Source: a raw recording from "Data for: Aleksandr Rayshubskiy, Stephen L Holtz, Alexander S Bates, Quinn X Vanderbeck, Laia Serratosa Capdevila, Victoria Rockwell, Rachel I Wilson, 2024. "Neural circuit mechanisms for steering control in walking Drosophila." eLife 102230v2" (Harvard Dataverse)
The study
The authors examine neural circuits for steering in walking Drosophila. This part of the deposit is volumetric two-photon imaging of the central complex: 177 trials of 60.5 s from four experimental and four control flies. Labels suggest that pump puffs (presumably ATP) were meant to activate P-EN1 neurons through the ATP-gated channel P2X2 while E-PG compass neurons were imaged; controls apparently lack the P-EN1 driver.

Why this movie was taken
It is one trial of that collection (experimental fly 17, trial 35), not chosen for what it shows. The fly is alive, inferred to be tethered on a ball; walking is not shown. Top: green is channel 1 (inferred GCaMP6f in E-PG neurons, brighter when calcium rises), magenta the red detector (source unknown). Bottom: green dF/F of the same field, black-red-yellow-white for 0 to 3.5, relative to each pixel's 20th percentile. 250 frames, 0.2421 s each. Inferred puffs at 6.5, 24.5, 40.6 and 59.8 s; substance, dose and site unrecorded. Each frame averages 3 volumes of 16 planes, so depths overlap. Smoothed, no motion correction: brain movement can alter dF/F. Neuropil unnamed (possibly ellipsoid body, oblique); orientation and scale unknown.

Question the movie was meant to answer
Does the green signal change over the trial, where in the field, and does any change relate in time to the puffs?

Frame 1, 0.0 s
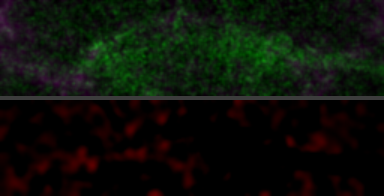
The E-PG neurons are the fly's compass cells. Known from other work, each arborizes in one wedge of the ellipsoid body and projects to the protocerebral bridge; local recurrent excitation plus broad inhibition normally confine their activity to a single bump that tracks heading. P-EN1 neurons receive E-PG input in the bridge and project back to the ellipsoid body offset by about one wedge, so when the fly turns, the more active side pushes the bump around. Here P-EN1 cells presumably carry P2X2, so an ATP puff should depolarize them, and the experiment asks whether the E-PG bump is thereby created, strengthened or moved. The first puff is inferred at 6.5 s.

For now the E-PG population appears near its calcium baseline. Resting GCaMP6f fluorescence fills a broad, arched neuropil, possibly the ellipsoid body seen obliquely, and is somewhat stronger in its two flanks, which may reflect neurite density as much as activity. The dF/F is only weak, scattered patches, many outside the neuropil, as expected from noise. No compact bump stands out; the compass may be weakly active, as is common in a fly standing still, but walking is not shown and overlapping depths could blur a faint bump.

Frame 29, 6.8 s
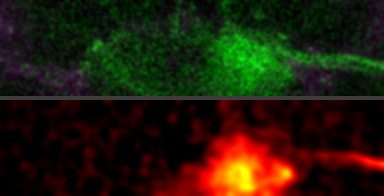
E-PG neurons low in one flank of the neuropil have become strongly active while the opposite flank stays near baseline. The compass was not silent before this. A compact bump arose in the upper part of this same flank at 1.2-1.7 s, with GCaMP6f dF/F up to about 1.2. A much fainter rise in the opposite flank around 2-3 s may have been a feeble, wandering bump. The upper flank became active again at 6.1-6.3 s, at about 0.8-0.9, just before the inferred puff. By 6.8 s, about 0.3 s after the puff, dF/F reaches roughly 2-3 and the core has jumped to the low flank. A neurite running laterally from that flank brightens too, so the calcium rise extends into E-PG processes outside the neuropil, probably axons; these cells are known to send output to the bridge and the gall (PMC5440168).

The jump and its size fit ATP opening P2X2 in P-EN1 cells, which would then excite E-PG neurons in the wedges they target, with recurrent excitation and broad inhibition probably sharpening the response. Because a weak bump began first, perhaps with movement, coincidence is not excluded. Brain motion is an unlikely cause, because landmarks elsewhere barely shift.

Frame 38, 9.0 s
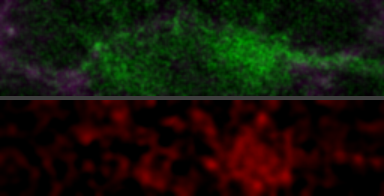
The driven E-PG neurons reach their peak and then fall nearly silent, so this is a brief evoked transient rather than a bump that stays on. GCaMP6f dF/F in the responding flank climbs to about 3.5 or beyond the scale by 7.3-7.5 s, roughly 1 s after the inferred puff. It is still high at 7.8 s, then collapses to about 1-1.5 by 8.3 s and a weak residue by 9.0 s. The lateral neurite and a small spot beside the flank, perhaps another process of these cells, rise and fade with it.

A decline this fast, partly set by GCaMP6f decay, suggests that E-PG spiking dropped soon after the peak, probably as ATP cleared or P2X2 currents waned. Recurrent excitation evidently did not hold activity at this level. The opposite flank stays near baseline, consistent with broad inhibition or simply no drive there. Activity fades in place, with no clear bump travelling around the arch.

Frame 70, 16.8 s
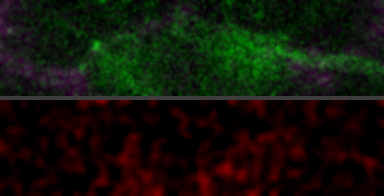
E-PG neurons in the flank that answered the puff become active again on their own, and this bump moves. Activity picks up low in the flank from about 10.0 s, in the wedges the puff had driven. GCaMP6f dF/F then reaches about 1.9 at 10.9 s, roughly half the evoked peak, with the lateral neurite brightening too. By 11.2-11.4 s the low part has faded and the activity lies higher, toward the apex, where it holds near 1.2 until 12.1 s before sinking into noise by 12.9 s. Two weaker episodes follow in the upper flank, at 13.6-14.1 s and at 15.8 s (about 1), and the flank has nearly gone quiet by 16.8 s.

No puff is inferred here. The start in the driven wedges allows some lingering ATP, but the move toward the apex is more like the compass's own dynamics, perhaps a turn in which P-EN1 input pushed the bump. The return to this flank could mean the compass kept its heading estimate, since a bump was here before the puff as well, or that these wedges are more excitable or better labelled. It also weakens the causal reading of the first response, although that response was much larger. The opposite flank shows no comparable bump.

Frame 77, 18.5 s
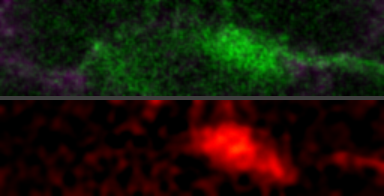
E-PG neurons in the previously responsive flank ignite again without a puff, this time abruptly and as a compact bump. They stay near baseline through 17.5 s. A faint rise appears at 18.0 s, GCaMP6f dF/F reaches about 1.2 at 18.2 s, and by 18.5 s it is about 1.5, a little below the strongest earlier spontaneous episode and under half the evoked peak. The outer part of the lateral neurite brightens from 18.2 s, so calcium again rises along E-PG processes too, while the opposite flank stays quiet.

Such a switch-like onset fits recurrent excitation amplifying a small input, with inhibition keeping other wedges silent; the start of a walking bout could supply that input, but behaviour is not shown. The bump ignites in the upper flank, not in the low wedges that the puff drove. That position, the silent gap, and 12 s since the inferred puff make lingering ATP less likely. Landmarks hold steady, arguing against brain motion. Because fast onsets here can be spontaneous, only the timing, larger amplitude and lower position now support a puff effect at 6.8 s.

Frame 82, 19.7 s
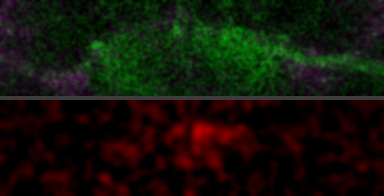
The E-PG bump shifts toward the apex of the arch as it weakens. GCaMP6f dF/F in the flank holds at 18.7 s, then more than halves by 19.0 s. Over the same time the wedges nearer the apex do not fade but rise further, reaching their maximum at about 19.4 s, before they too decline by 19.7 s. The outermost part of the flank and the lateral neurite go quiet by 19.0 s.

Because one part of the arch rises while its neighbour falls, this is better explained by a moving bump than by unequal decay of a broad one. It fits a turn in which P-EN1 input favours neighbouring wedges, although the turn itself is not shown. The drop in the flank at 19.0 s is at least as fast as GCaMP6f usually decays, so spiking there probably stopped almost at once. A small process becomes clearer at the apex then, so a slight depth shift of the brain may contribute. Like the earlier spontaneous episodes, this bump is not sustained. The opposite flank shows only noise-level patches.

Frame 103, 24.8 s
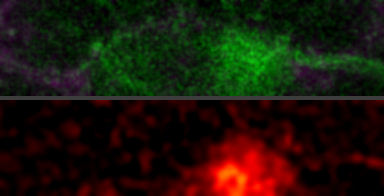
E-PG neurons in the same flank fire strongly again, about 0.3 s after the second inferred puff. The bump left near the apex at 19.7 s faded first: it was only a faint smear by 20.4 s and lost in noise by 22.4 s. The flank was still quiet at 23.8 s, yet by 24.8 s GCaMP6f dF/F reaches about 1.8 at its core, with a weaker rise in the outer lateral neurite. The opposite flank stays near baseline.

A second response with nearly the same delay, from a silent compass, strengthens the case for a puff effect, though spontaneous onsets in this flank still allow coincidence. The core lies low in the flank, away from the last bump, so the drive probably recruits a fixed set of wedges, as expected if ATP excites the same P-EN1 cells each time, rather than reviving the remembered heading. A puff that startles the fly into moving could also do this; control flies would help separate the two.

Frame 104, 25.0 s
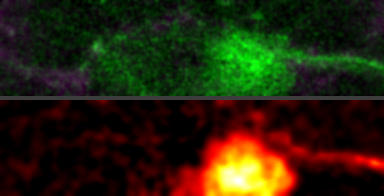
The second puff response grows explosively: within one frame, about 0.5 s after the inferred puff, E-PG calcium roughly doubles and activity spreads across almost the whole flank. The low core rises from dF/F of about 1.8 to about 3.4, close to the first evoked peak and nearly twice the strongest spontaneous episode. That makes a chance bump less likely, although a strong puff-triggered movement could still contribute.

The activity expands around its starting site rather than travelling, with a weak fringe toward the midline. Such growth probably reflects P-EN1 drive recruiting neighbouring wedges, amplified by E-PG recurrence. GCaMP6f also lags spiking, so firing may already have peaked. The lateral neurite now brightens along its length, consistent with calcium rising in E-PG axons; its sharper outline suggests a slight focus change may add to that signal. The opposite flank stays near baseline, so the drive remains local, perhaps helped by broad inhibition.

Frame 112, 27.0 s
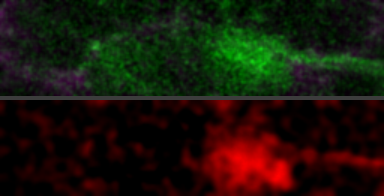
The second puff response runs its full course: the driven E-PG neurons climb for about another 0.5 s, then collapse as abruptly as after the first puff. GCaMP6f dF/F exceeds the scale at the low core by 25.3 s and over most of the flank by 25.5 s, about 1 s after the inferred puff, when the response is broadest. It is still high at 25.8 s, then falls to about 2.7 by 26.2 s and 1.3 by 26.7 s. Calcium kept rising past 25.0 s, so my suggestion that firing had already peaked then now looks unlikely.

The fall is close to the speed of GCaMP6f decay, so E-PG spiking probably dropped sharply once P-EN1 drive waned, and recurrence again failed to hold the peak. The lateral neurite and the small processes beside the flank are brightest around 25.5-26.0 s and fade with it, as expected if they belong to the same cells. The decline stalls near 1.2 at 27.0 s, in place, which could be residual drive or a weak intrinsic bump. The opposite flank shows no response.

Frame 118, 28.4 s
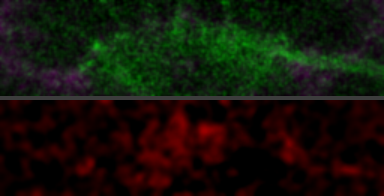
The E-PG neurons reignite about 3 s after the second inferred puff, and this time their activity clearly moves. GCaMP6f dF/F dips slightly at 27.2 s, then climbs to about 2 by 27.9 s as the bump tightens and its core shifts from the low, outer flank toward the apex. The outer wedges fade while those nearer the apex rise, so this is more than uneven decay. The stall at 27.0 s therefore now looks more like an intrinsic bump emerging than residual drive.

The movement fits P-EN1 input pushing the bump as the fly turns, possibly after a puff-triggered movement, or the compass leaving the wedges ATP had favoured.

By 28.2 s the bump drops to about 0.6, and by 28.4 s only weak patches lie around the apex and midline. That single-frame fall seems too fast for GCaMP6f decay alone; the sharper neurite base suggests a slight depth shift contributes. Whether the bump continues past the apex is unclear.

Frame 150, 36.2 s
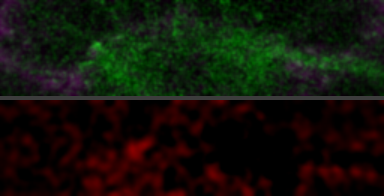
The E-PG bump flares once more, at the apex, before the compass settles into weak, unstable activity. After the near-silence at 28.4 s, GCaMP6f dF/F reaches about 2.1 in a compact patch near the apex at 28.7 s and about 1.8 at 28.9 s, while the low wedges that the puff drove stay at baseline. The bump seen in the flank at 27-28 s has therefore reached the apex, as when P-EN1 input shifts the compass during a turn. Its brief disappearance was either a lapse in firing or a slight depth shift of the brain. It then drops below 1 by 29.2 s, lies slightly back toward the flank, and fades by 29.9 s.

From there activity is diffuse and close to noise. One short bump stands out in the upper flank at 33.8 s, at about 1.3, and is gone a frame later; such brevity suggests a few spikes rather than a sustained heading signal. At 35.7-36.2 s that flank sits at or below its baseline while the opposite flank is slightly raised, by about 0.15 averaged over its area. Activity may have passed to the other side with broad inhibition silencing the first, but the rise is barely above noise and no crossing is resolved. No puff is inferred here, so intrinsic activity is the likelier cause.

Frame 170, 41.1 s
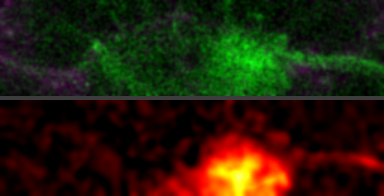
The driven E-PG neurons fire strongly for a third time, about 0.5 s after the third inferred puff. At 40.3-40.6 s they were near baseline, with only a weak remnant closer to the apex; the low core stirs at 40.8 s, and by 41.1 s GCaMP6f dF/F reaches about 3 low in the same flank, with a weaker fringe toward the midline. Three large responses to three inferred puffs at similar delays make coincidence unlikely. The core again lies low, away from the remnant, which favours ATP recruiting a fixed set of wedges through P-EN1 over amplification of the current bump; puff-triggered movement remains possible. The outer lateral neurite brightens too, though a sharper outline hints at a small focus change.

Before the puff, an intrinsic bump appeared in the upper flank at 37.9 s, at about 1, then waxed and waned for some 2 s while its centre drifted toward the apex, as the bump at 18.5 s had done. The opposite flank, faintly raised at 36.2 s, was back in the noise by 36.9 s and stays quiet now.

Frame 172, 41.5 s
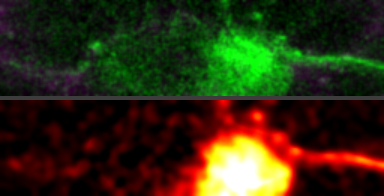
The puff-driven E-PG neurons are still on the rising phase of their third response, and it follows nearly the same course as the second. GCaMP6f dF/F passes the top of the scale at the low core by 41.3 s, about 0.7 s after the inferred puff, and over a larger area by 41.5 s, while the upper flank climbs to about 3. The activity swells around its original core rather than travelling, as expected if sustained P-EN1 drive recruits neighbouring wedges and E-PG recurrence amplifies it. Because the display saturates, the peaks cannot be ranked.

The lateral neurite brightens first in its outer part, then back to the flank. Conduction would take milliseconds, so this order probably reflects baseline or focus differences rather than spread. The neurite and the small processes above the flank sharpen, so a slight depth shift may add to their rise, but not readily to the flank's much larger one. The opposite flank stays near baseline.

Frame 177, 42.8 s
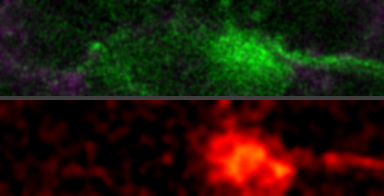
The puff-driven E-PG neurons pass their third peak and begin the same rapid collapse, but the upper part of the flank holds its activity longer than after the second puff. The response is broadest at 41.8 s, about 1.2 s after the inferred puff, with GCaMP6f dF/F beyond the scale over much of the flank. The low core then falls steadily, to about half by 42.3 s and a quarter by 42.8 s. This is near the speed of GCaMP6f decay, so spiking there probably dropped sharply as P-EN1 drive waned. The upper flank instead levels off near 1.3-1.4 at 42.5-42.8 s, which implies continued firing.

The activity therefore shifts upward, away from the wedges where the puff acts most strongly. An intrinsic bump emerging from the driven response, as at 27-28 s, would do this; residual drive spread over neighbouring wedges is also possible, and no separate travelling bump has formed. The lateral neurite and the small process above the flank peak around 41.8-42.0 s, then fade at nearly the same rate as the low core, as expected if they belong to the same cells. The opposite flank shows no response.

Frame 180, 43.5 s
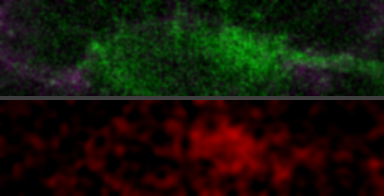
The driven E-PG neurons give up their plateau and complete the third collapse. GCaMP6f dF/F in the upper flank still holds at 43.0 s, with a local maximum near 1.6, then drops by nearly half within one frame and is at a maximum of about 0.8 by 43.5 s. A fall this quick, close to GCaMP6f decay, suggests that the firing behind the plateau largely stopped after 43.0 s.

The low core had already lost most of its signal by then, so through 43.5 s the centre of activity keeps moving up the flank toward the apex. Residual P-EN1 drive should linger longest in the wedges it excites most, so this pattern fits better with an intrinsic bump that took over from the driven response and then failed. Uneven decay of a broad response cannot be excluded. At a similar delay after the second puff, activity was moving the same way but growing again, so the outcome differs even though the direction is shared. The opposite flank has only faint, scattered patches, too weak to count as a bump released from inhibition.

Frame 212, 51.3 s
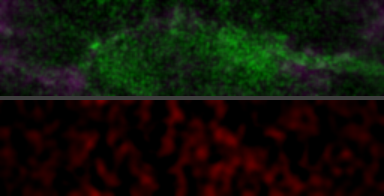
The E-PG neurons return to baseline after the third puff response, then produce one more brief bump without an inferred puff. The remnant at 43.5 s is almost lost in noise by 44.7 s, so it was either the tail of the driven response or a bump too weak to sustain itself. After a quiet 46.2 s, GCaMP6f dF/F in the same flank reaches about 1.1 at 47.4 s, weaker than the larger spontaneous episodes and well below the evoked peaks. It is gone by 48.6 s, and the flank stays near baseline through 51.3 s.

This bump is strongest on the flank's apex side, with a tail toward the low outer edge and a faint rise in the outer lateral neurite. That placement, nearly 7 s after the puff, fits intrinsic compass activity better than renewed P-EN1 drive, perhaps during a short bout of movement. Earlier reactivations followed puffs by about 3-5 s, so the variable delay argues against a stereotyped rebound. The opposite flank shows no bump, so activity still favours one side even without a puff.

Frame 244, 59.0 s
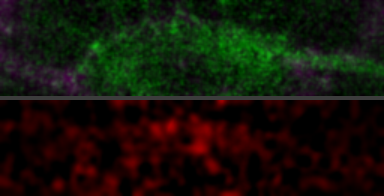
The E-PG compass produces two longer intrinsic bumps without an inferred puff, and both move along the same wedges toward the apex. The first starts in the upper flank at about 51.5 s, grows to GCaMP6f dF/F of about 1.8 on the apex side at 52.5 s, and by 53.0-53.5 s has thinned out near the apex. The second starts at 57.1 s a little farther out, reaches about 1.9 at 57.6 s and lies nearer the apex by 58.1-58.6 s. Each holds for about 1.5 s, so recurrent excitation can sustain activity here longer than in most earlier spontaneous episodes. Both include a faint rise in the lateral neurite. They remain about half the evoked peaks and lie higher than the puff-driven core.

A repeated path toward the apex fits P-EN1 input pushing the bump the same way each time, as when a fly turns in one preferred direction, but turning is not shown. Reappearance after silence could mean the compass retained its heading, or that these wedges are more excitable. At 55.2 s the flank falls below its baseline, so E-PG firing may have dropped further; a thin edge signal in the opposite flank suggests slight brain displacement contributes.

By 59.0 s only weak patches remain around the apex, about 0.7, leaving the usual puff site near baseline.

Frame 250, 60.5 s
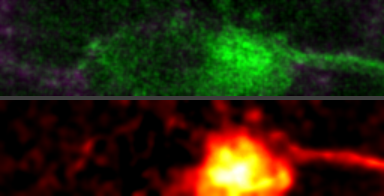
The driven E-PG neurons answer the fourth inferred puff, again starting from near silence. The weak apex activity fades into noise by 59.5 s, and only a diffuse trace lies over the apex and upper flank at 59.8 s. A faint rise follows in the flank at 60.0 s. GCaMP6f dF/F then reaches about 1.7 at the low core by 60.3 s and about 3.5 or more by 60.5 s, some 0.7 s after the puff, while activity swells around that core. The lateral neurite and a small process above the flank brighten too; the neurite's sharper outline allows a slight focus contribution.

Four large responses to four inferred puffs, in the same wedges and regardless of the preceding bump, make a puff effect very likely. They fit P-EN1 drive imposed on a fixed part of the compass, though this trial cannot exclude puff-triggered movement or direct effects of ATP. The opposite flank stays near baseline, and the recording ends before any decay.

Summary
E-PG neurons are the fly's heading compass. In other work, recurrent excitation and broad inhibition hold their activity in one bump, which P-EN1 neurons push during turns; activating P-EN neurons reliably raises E-PG calcium (PMC5440168). Here the E-PG population starts near baseline, with small bumps in one upper flank at 1.2-1.7 s and from 6.1 s. After inferred puffs at 6.5, 24.5, 40.6 and 59.8 s, presumably ATP acting through P2X2 on P-EN1 cells, the low part of that flank fires strongly. Calcium is clearly up within about 0.3-0.5 s each time, and dF/F reaches about 3.5 or more. Activity swells around the low core, and a lateral neurite brightens too. The first three responses collapse over roughly 1-2 s after their peaks, so recurrence does not hold them; the recording ends during the fourth. Between puffs, weaker intrinsic bumps (about 1-2) come and go, mostly higher in that flank, for example at 10.9, 18.5, 52.5 and 57.6 s, and several drift toward the apex. After the second puff, activity reignites at 27-28 s and reaches the apex at 28.7 s. The opposite flank shows no convincing bump.

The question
Yes, the GCaMP6f signal changes, mainly in one flank and its lateral neurite, with weaker activity around the apex. The largest changes follow all four inferred puffs (6.8-7.5, 24.8-25.5, 41.1-41.8 and 60.3-60.5 s), whatever the preceding activity, so a temporal relation is very likely. Smaller changes have no puff nearby: 18.5, 52.5 and 57.6 s are the clearest. Two other trials of this fly (10 and 23) show the same low core after every puff examined, even when the bump had just been in the opposite flank. Two trials of one control fly, with nine puffs each, show no comparable puff-locked rise. This favours P-EN1 drive over startle or a direct ATP effect, but one control fly is little and walking is not shown. Brain motion is small (a few pixels of slow drift) and cannot explain the flank's response; a slight depth shift may affect the neurite.

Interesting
First, intrinsic bumps in this trial keep returning to the flank that puffs drive. They do so before the first puff of the trial, and in trial 10 of the same fly strong bumps repeatedly occupy the opposite flank. Better labelling or excitability of one side is therefore unlikely to be the whole reason; the compass may be keeping its heading, although drive from earlier trials could have biased it. The recurrence is fairly certain, its cause is not. Compare with walking data and move the pipette.

Second, the evoked core lies lower than most intrinsic bumps, and after each of the first three puffs later activity lies nearer the apex (10.9-11.4, 27.0-28.7 and 42.5-43.5 s). Several unprompted bumps drift the same way (18.5-19.4, 37.9-39.6, 51.5-53.0 and 57.1-58.1 s). The compass may be leaving an imposed position for its earlier heading, or the fly may prefer to turn one way. I am fairly sure of the offset and drift, less so of their meaning. Unwrapped single-plane imaging with turning velocity, across many puffs, would test it.

Third, the decline differs: activity fades and returns after the first puff, stalls and reignites after the second, and holds in the upper flank before failing after the third. Network state or locomotion may decide whether a bump survives the drive. Confidence is low with so few puffs; compare decays between walking and standing, with motion correction.

